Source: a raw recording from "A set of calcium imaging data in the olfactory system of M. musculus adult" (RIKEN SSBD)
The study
In vivo two-photon GCaMP imaging of sensory neuron cell bodies, their axon terminals in glomeruli, and mitral/tufted cells, comparing activity during nasal airflow (natural breathing, artificial sniffing or continuous flow) and during odors at several dilutions.

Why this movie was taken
It is one of a series of odor trials, not selected for what it shows. A living, tracheotomized adult mouse expresses GCaMP3 (brighter when calcium rises) in mitral/tufted cells, probably dendrites in glomeruli (inferred). Odor: acetophenone 1:100 (from the file label), for 12 s. Onset is not recorded; about 55 s is inferred from sampled trials of the series, giving an end near 67 s. Artificial sniffing, one cycle per 0.6 s, is also inferred. Both panels show the same 509 x 24 µm strip, 0.66 µm per pixel. Top: fluorescence (gray). Bottom: dF/F against the mean of 48-53 s: black no change, red +30%, yellow +80%, white +150% or more, blue -25%, cyan -50%; 4 µm blur, detector offset not subtracted. 264 frames, 0.106 s apart, each averaging 3 scans, cover 48.0-75.9 s of 81 s. No motion or bleaching correction, so shifts or drift may mimic signal.

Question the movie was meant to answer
Does fluorescence along the strip change around the odor period, where and when, and does it follow the sniff cycle?

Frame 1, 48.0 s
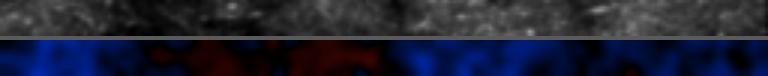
Mitral and tufted cells are the output neurons of the olfactory bulb, and here they carry GCaMP3, which brightens as calcium rises with synaptic drive and spiking. Each principal mitral or tufted cell typically sends one apical tuft into a single glomerulus, where it receives input from sensory axons that share one odorant receptor, while periglomerular and short-axon cells restrain or reshape that input. The strip's finely mottled neuropil, broken by darker gaps, fits dendritic tufts in several neighbouring glomeruli, though the boundaries are uncertain. Because many sensory neurons also respond to airflow pressure, each artificial sniff can drive the circuit without odor. Acetophenone, expected near 55 s, will test which glomeruli add an odor response, which are suppressed, and whether sniff-locked activity persists.

The network is now in its pre-odor state, and it is not uniform: the patch near one end and a broad stretch just past the middle sit modestly below their own baseline mean, while the neuropil between them is slightly above it. Neighbouring glomeruli may be at different phases of sniff-driven activity, or fluctuating spontaneously. Small tissue shifts or slow drift could give the same pattern, and one frame cannot reveal a rhythm.

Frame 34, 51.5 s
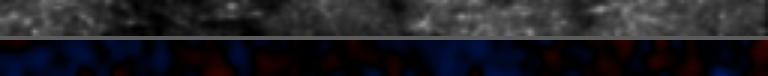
The mitral/tufted network pulses with each artificial sniff before any odor is given. Averaged over each region, calcium in the near-end patch swings about ±9%, in the main stretch past the middle about ±8% and at the far end about ±6%, once every 0.60 s, so the low state at 48.0 s was a sniff trough. Each airflow pulse probably excites pressure-sensitive sensory neurons, whose axons then release glutamate onto the tufts; in other work airflow alone drives sensory axons in about half of all glomeruli (PMC13116878).

The pulses are not uniform. The darker zone moves by only a percent or two, and the tufts before the middle barely change, tending to be highest when the near end is lowest. Glomeruli with little airflow-sensitive input, or with inhibition timed to the sniff, would behave this way. A fluctuation shared by the whole image cannot explain such differences, and the tissue moves sideways by less than 0.1 µm, although a small contribution from focus remains possible.

The mean level of every region stays within a few percent, so nothing is slowly relaxing. These sniff-driven peaks, about 10%, are the size an acetophenone response must exceed.

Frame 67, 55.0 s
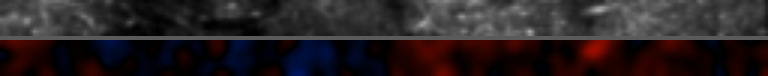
The airflow-driven rhythm continues unchanged up to the inferred odor time, and each glomerular region keeps its own place in the sniff. The near-end patch still swings about ±9%, the main stretch ±8% and the far end ±6%. On average the main stretch peaks about 0.04 s before the near end and 0.06 s before the far end, while the tufts before the middle swing only about ±1.5% and peak some 0.2 s earlier than the near end. Different airflow sensitivity of the sensory neurons feeding each glomerulus could set this order. So could the mix of mitral and tufted cells, whose sniff timing diverges in anesthetized mice (PMC7378796), or inhibition timed to the sniff.

The peak at 54.4 s is slightly larger than usual at the far end, about +12% against the usual 4–9%, while the near-end patch reaches about +9% and the main stretch +10%, within their usual range. One stronger sniff volley in that region is enough to explain it. The next volley, at 54.8–54.9 s, is ordinary again, and 55.0 s falls on its declining phase. No region has left its pre-odor range, so there is no sign of acetophenone yet.

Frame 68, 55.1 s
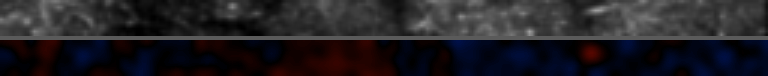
The network is in the falling phase of an ordinary sniff cycle. In a tenth of a second the main stretch goes from about +4% to −2% and the far end from +3% to −2%, while the near-end patch slips from +3% to about zero. Falls of this size and speed ended each of the preceding airflow volleys, so they fit sensory release stopping while calcium clears, and need no tilt of the bulb.

The tufts before the middle instead rise, from about −2% to +4%. They usually run out of step with their neighbours, but this exceeds what they normally show at this phase by about three times their usual scatter. It could be the first trace of odor-driven input, or an unusually large fluctuation; one frame at this size cannot tell them apart. The small site beside the dark gap falls back from about +17% to +9%, so its brief rise was not lasting.

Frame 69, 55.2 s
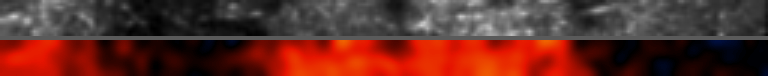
Mitral/tufted tufts in several glomerular regions now turn on together, the first change well beyond the airflow rhythm. Within about 0.1 s the near-end patch reaches about +24%, the tufts before the middle +31% and the main stretch past it +32%, against pre-odor sniff peaks of about 10% at most sites. The darker zone between them reaches only about +5%, and the far end stays at about +1%. Bright dendritic details intensify in place, and the rise stops abruptly at the dark gap, so calcium entry explains this better than movement.

The timing fits acetophenone's inferred arrival, carried in by the sniff due at this moment. Sensory axons probably release glutamate onto the tufts, where synaptic input, spikes and shared excitation within a glomerulus let calcium in quickly. The tufts before the middle scarcely followed airflow but respond as strongly as their neighbours, which points to odor rather than a stronger airflow pulse. The still-quiet far end may lack strongly acetophenone-sensitive input, or be delayed or inhibited.

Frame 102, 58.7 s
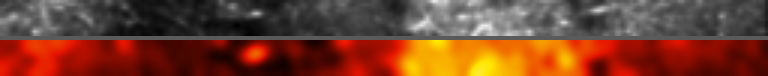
The mitral/tufted network answers acetophenone with a strong volley on every sniff, and the regions adapt at different rates. In the main stretch calcium climbs to about +118% at 56.1 s, then swings between peaks near +108% and troughs near +61% by 58.7 s. The near-end patch adapts faster, from peaks of +90% to about +62%, with troughs down to +27%. The tufts before the middle peak first, at +47% by 55.3 s, and drop within a second to swings of about +15 to +30%, which they hold; they stay active beside the much stronger main stretch. The far end starts about 0.1 s after the others, then peaks at +54% at 56.6 s, so it was delayed rather than unresponsive.

Repeated calcium entry with each inhalation, on a floor that never returns to baseline, favours odor over one strong sniff. Receptor adaptation, presynaptic inhibition of sensory axons or periglomerular inhibition could produce the uneven decline, and the early-peaking tufts suggest fast inhibition or quickly adapting input. All regions now peak within about 0.04 s of each other, and the near end slightly leads the main stretch, reversing their pre-odor order; odor has probably replaced airflow as the signal that sets their timing.

A compact process in the darker zone reaches about +70% by 56.2 s and is still at +40–55% at 58–58.7 s; it is probably a dendrite or small cell.

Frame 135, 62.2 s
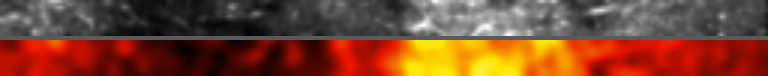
The mitral/tufted network keeps firing a volley on each sniff while adaptation slows rather than stops. Main-stretch peaks ease from about +107% to +95% and its troughs from +57% to +50%. The near-end patch declines proportionally more, from peaks of +57% to +47% and troughs of +27% to about +18%. The tufts before the middle are nearly steady at about +14 to +30%, and the far end at about +13 to +43%. Sensory release seems to be settling into balance with inhibition and calcium clearance in some glomeruli sooner than in others. The sharp border persists, so the strongest drive probably remains confined to one glomerulus or a few.

The compact process in the darker zone fades gradually, its sniff peaks falling from about +54% to +29%, and it keeps pulsing in step with its neighbours. Its faster decline suggests adapting input or growing inhibition of that dendrite or small cell, not a sudden loss.

The shared dips and rises in all regions are the 0.60 s sniff rhythm, now more than twice its pre-odor size in the main stretch. The darkest neuropil shows almost none of it, so the beat is not an image-wide fluctuation.

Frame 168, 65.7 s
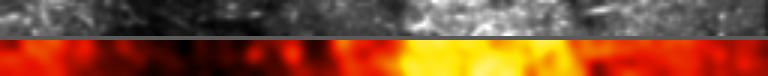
The mitral/tufted network still answers every sniff about 10 s into acetophenone, with only a slow further decline. The main stretch swings between peaks of about +90–97% and troughs near +50%, its cycle average easing from about +77% to +72%. Near-end peaks fall from about +49% to +39%. Continued sensory release with each inhalation probably keeps pace with calcium removal and inhibition, while receptor adaptation or presynaptic inhibition trims the input a little.

The beat repeats every 0.60 s in all responding regions with nearly the same phase, matching the artificial sniff, so each inhalation of odor adds calcium that partly decays before the next.

The tufts before the middle go the other way: their peaks grow slightly, from about +28% to +32–34%, the strongest at fixed spots near the border, where light from the brighter neighbour may contribute. Their input or their release from inhibition therefore does not simply follow the main stretch. The compact process in the darker zone pulses together with its neighbours, its peaks slipping from about +33–36% to near +25%.

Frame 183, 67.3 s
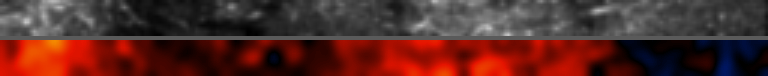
The mitral/tufted network fires two last full odor volleys, then one expected volley fails to arrive. The main stretch swings from about +45% to +87% at 66.2 s, down to +41%, and up to +90% at 66.8 s. From there calcium only falls, reaching +22% at 67.3 s, when another peak is due. The far end drops from +33% to about zero and the tufts before the middle from +33% to +12% in the same way. The missing sniff response means the main glomerulus has probably lost its odor-driven sensory input. Counting from the first burst, the main stretch has given 20 volleys at 0.6 s, which equals the stated 12 s exposure.

The near-end patch does respond to that sniff, rising from +10% at 67.1 s to +33%. Airflow itself or residual odor therefore still excites its sensory neurons.

The decline after the last volley loses about 40 points in 0.3 s, close to the 45 points lost after each earlier peak. The falls within the sniff cycle are thus no faster than calcium and GCaMP3 decay themselves here, so rhythmic focus movement is not needed to explain them.

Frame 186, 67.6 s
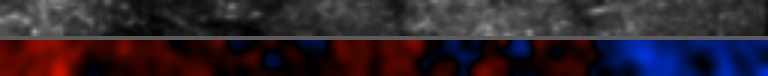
The mitral/tufted network is shutting down as acetophenone drive ends and calcium is cleared. Over 0.2–0.3 s the main stretch falls from about +22% to +1%, the tufts before the middle from +12% to +4%, and the compact process in the darker zone fades almost completely. With little glutamate arriving, pumps and buffers lower dendritic calcium faster than it enters. The smooth main-stretch fall, with a time constant near 0.45 s, fits indicator decay after a single last volley.

The near-end patch also drops, from +33% to about +13%, but it has just answered a sniff, so this is the falling side of its own pulse rather than the end of its excitation.

The far end passes through zero to about −10%, below its pre-odor mean. The sensory input that airflow sustained there before odor may be missing too, through adaptation of its sensory neurons or inhibition of their terminals; inhibition of the tufts themselves is another possibility. The next sniff should show whether airflow alone restores activity.

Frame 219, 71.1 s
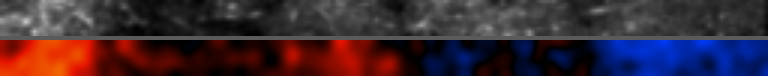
The glomeruli part ways after acetophenone, each keeping or losing its sniff response. The near-end patch pulses on every sniff, from troughs of about +5–13% to peaks of +35% at 67.9 s and +42–48% from 68.6 s, with swings nearly twice those before odor. The tufts before the middle, almost silent to airflow earlier, now pulse too, peaking at about +23% at 69.2 s and +19–20% by 71.0 s, strongest at a few fixed spots. The main stretch undershoots to about −13% at 68.4 s, then swings between about −12% and +6%, near its pre-odor range. The far end sinks to −15 to −20% and its pulses almost vanish, from about 12 points before odor to 2–4.

Lingering odor or heightened airflow sensitivity could drive the near end and the tufts before the border. At the far end the level and the sniff response fall together, as expected if sensory input fails. Adapted sensory neurons or presynaptic inhibition could do this; in other work mitral/tufted suppression nearly always came with reduced glutamate input (PMC8059884).

A focus or tilt artifact fits poorly, because it would have to abolish the beat at one end while enlarging it at the other. The same divergence recurs in three other acetophenone trials of this field.

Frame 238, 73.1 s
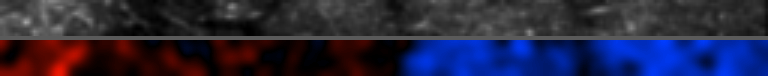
The near-end glomerular region keeps pulsing well after acetophenone should have ended, without weakening. Its calcium swings between peaks of about +40–44% and troughs of +10–14% every 0.60 s, so airflow or lingering odor probably still drives sensory release with each sniff. The tufts before the border follow in step but fade, their peaks falling from about +17% to +13%, as if their after-odor drive is dying away.

The main stretch keeps the same beat at a slightly sinking level, from peaks of about −1% and troughs of −11% to −5% and −15% at 73.1 s. Its swings are not much smaller than before odor, so airflow input still reaches it.

The far end stays lowest, at about −13 to −19%, but its pulses grow from the 2–4 points seen just after odor to about 5–6. Its sensory drive may be starting to recover from adaptation or presynaptic inhibition while its mean level is still depressed. Such region-specific changes in both level and pulse size argue against uniform dimming or a shared focus movement.

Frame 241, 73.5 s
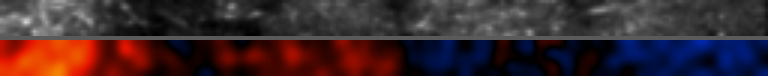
Another sniff volley sweeps the glomerular regions, some 6 s after acetophenone should have ended. From its trough near +12% at 73.1 s, the near-end patch starts slowly at +15%, jumps to about +38% at 73.3 s and holds there at 73.5 s, with its brightest processes near +50%. The tufts before the border climb from +2% to about +12%. The peak comes some 0.6 s after that at 72.8 s, so the next inhalation probably released sensory glutamate, the near end being most sensitive to airflow or lingering odor.

The main stretch lifts from about −15% to −2%, and the far end from −17% to −7%. That is the far end's largest pulse since the odor ended, so its sniff drive is returning even though its mean level remains low.

The processes stay in place to within about 0.2 µm during the volley, so sideways movement does not produce it.

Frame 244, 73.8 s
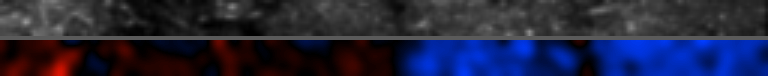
The glomerular regions relax together after the sniff volley, as expected if sensory glutamate release stops and mitral/tufted dendrites clear calcium before the next airflow pulse. The near-end patch falls from about +38% to +30%, +17% and then +7% by 73.8 s. The tufts before the border fall from about +12% to +2%, the main stretch from −2% to −15%, and the far end from −7% to −17%. This trough follows the one at 73.1 s by about one sniff period.

One process within the inner half of the near-end patch stays near +27%, probably a dendrite with stronger input or slower calcium clearance; it was raised in the previous trough too.

The processes hold their positions. The fall is slow at first and then faster, as it was when odor drive ended, which fits release continuing briefly after the peak before decay takes over. The near end loses about 31 points, the main stretch 13, the far end 10 and the darker zone 5, so the dimming is far from uniform and local calcium decay explains it better than a loss of focus.

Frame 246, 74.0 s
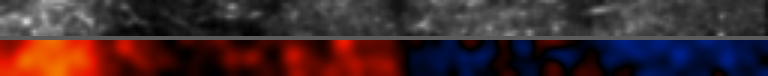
The next volley arrives on schedule, so sniff-locked drive is still reaching the mitral/tufted tufts about 7 s after acetophenone should have ended. Calcium in the near-end patch climbs from about +7% at 73.8 s to +23% at 73.9 s and +40% at 74.0 s, with local peaks near +50%. The whole patch rises together by a similar amount; the inner process looks brightest mainly because it never fell as far. Shared input from one set of sensory axons, with excitation coupled between the tufts of a glomerulus, would give such a common rise. It weakens steeply at the patch's inner edge.

Tufts before the border reach about +15%, the main stretch recovers from about −15% to −2%, and the far end from −17% to −7%. All regions thus keep the beat around different levels, with the near end gaining about 33 points and the main stretch 13.

The climb takes about 0.2 s, whereas the preceding fall took about 0.3 s. Fast calcium entry followed by slower clearance and indicator decay would give this asymmetry.

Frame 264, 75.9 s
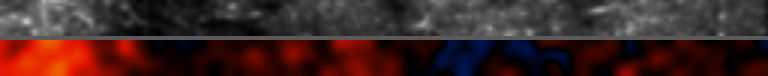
The mitral/tufted network keeps a regular sniff-locked beat, and the far end regains its response within it. The near-end patch peaks at about +39–41% at 74.0, 74.6, 75.25 and 75.8 s and falls to +8–10% between, 0.60 s per cycle on average, matching the artificial sniff. Airflow or lingering odor therefore probably still triggers sensory glutamate release. The tufts before the border follow more weakly, at about +2 to +13%. One process in the inner half of the near-end patch again stays at about +20–30% in each trough.

The far end's peaks climb from about −7% at 74.0 s to −2%, +1% and +4% by 75.9 s, while its troughs rise from −17% to about −11 to −13%. Its swings are back to about 12 points, the size they had before odor. Sensory drive has probably recovered from adaptation or presynaptic inhibition, so each volley succeeds again, although the mean is still slightly low. The main stretch swings between about −13% and +2%.

The near end does not grow alongside, which argues against a shared sampling or focus effect; the same delayed recovery at the far end recurs in other acetophenone trials of this field.

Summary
Mitral and tufted cells carry the olfactory bulb's output. Their tufts collect sensory glutamate within glomeruli, while local inhibitory cells restrain them. Before odor (48.0–55.1 s) airflow alone drove a pulse every 0.60 s: about ±9% at the near end, ±8% in the main stretch past the middle and ±6% at the far end, with the tufts before the middle nearly silent. At 55.2 s the near end and the tufts on both sides of the middle rose together by about 24–32%, consistent with acetophenone arriving; the far end followed about 0.1 s later. Every region then pulsed on a raised floor. The main stretch peaked at +118% at 56.1 s and adapted slowly to swings of about +41 to +90%; the near end adapted faster, from +90% peaks to about +41%; the tufts before the middle peaked first and then held about +13 to +34%. The last full volley came at 66.8 s, and the main stretch decayed with a time constant near 0.45 s. Afterward the near end kept pulsing to about +40–48%. The main stretch swung around slightly below baseline. The far end fell to −15 to −20% with almost no pulse, then regained its full swing by 75.9 s.

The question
Yes. Fluorescence changes around the inferred odor period, most strongly past the middle, next at the near end, then at the far end and in the tufts before the middle. It follows the sniff cycle before, during and after odor, with a period of 0.60 s in each. Twenty main-stretch volleys fit the 12 s exposure. Focus movement is an unlikely cause: the darkest neuropil shows almost no beat, sideways shifts stay within about 0.25 µm, the beat vanishes at the far end while it grows at the near end, and falls within a sniff are no steeper than the decay after odor. Three other acetophenone trials show the same sequence. Odor timing and the sniff itself were not recorded, and without a clean-air trial odor specificity is unproven.

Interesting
First, after odor the far end loses both its level and its sniff response for several seconds while the near end pulses nearly twice as strongly as before. Adapted sensory neurons or presynaptic inhibition could silence the far end; lingering odor or raised airflow sensitivity could drive the near end. Confidence in the divergence is high, in its cause low. Imaging sensory axon terminals in the same glomeruli, with clean-air trials and GABA-receptor block, would separate these.

Second, timing changes with odor. Before it, the main stretch peaks about 0.04 s ahead of the near end and 0.06 s ahead of the far end; during it all regions peak within about 0.04 s and the near end slightly leads. The shift recurs across trials, so confidence is moderate to high, though slow GCaMP3 blurs it. Faster imaging with a recorded airflow signal would test whether odor resets sniff phase.

Third, tufts before the middle barely follow airflow before odor, peak first at onset, hold their odor response, then pulse with airflow for seconds afterward, fading from about +23% to +13%. Lasting odor, altered inhibition or heightened sensory sensitivity could explain this. Confidence in the pattern is high, although light from the neighbour contributes during odor; silencing periglomerular or short-axon cells would test the role of inhibition.

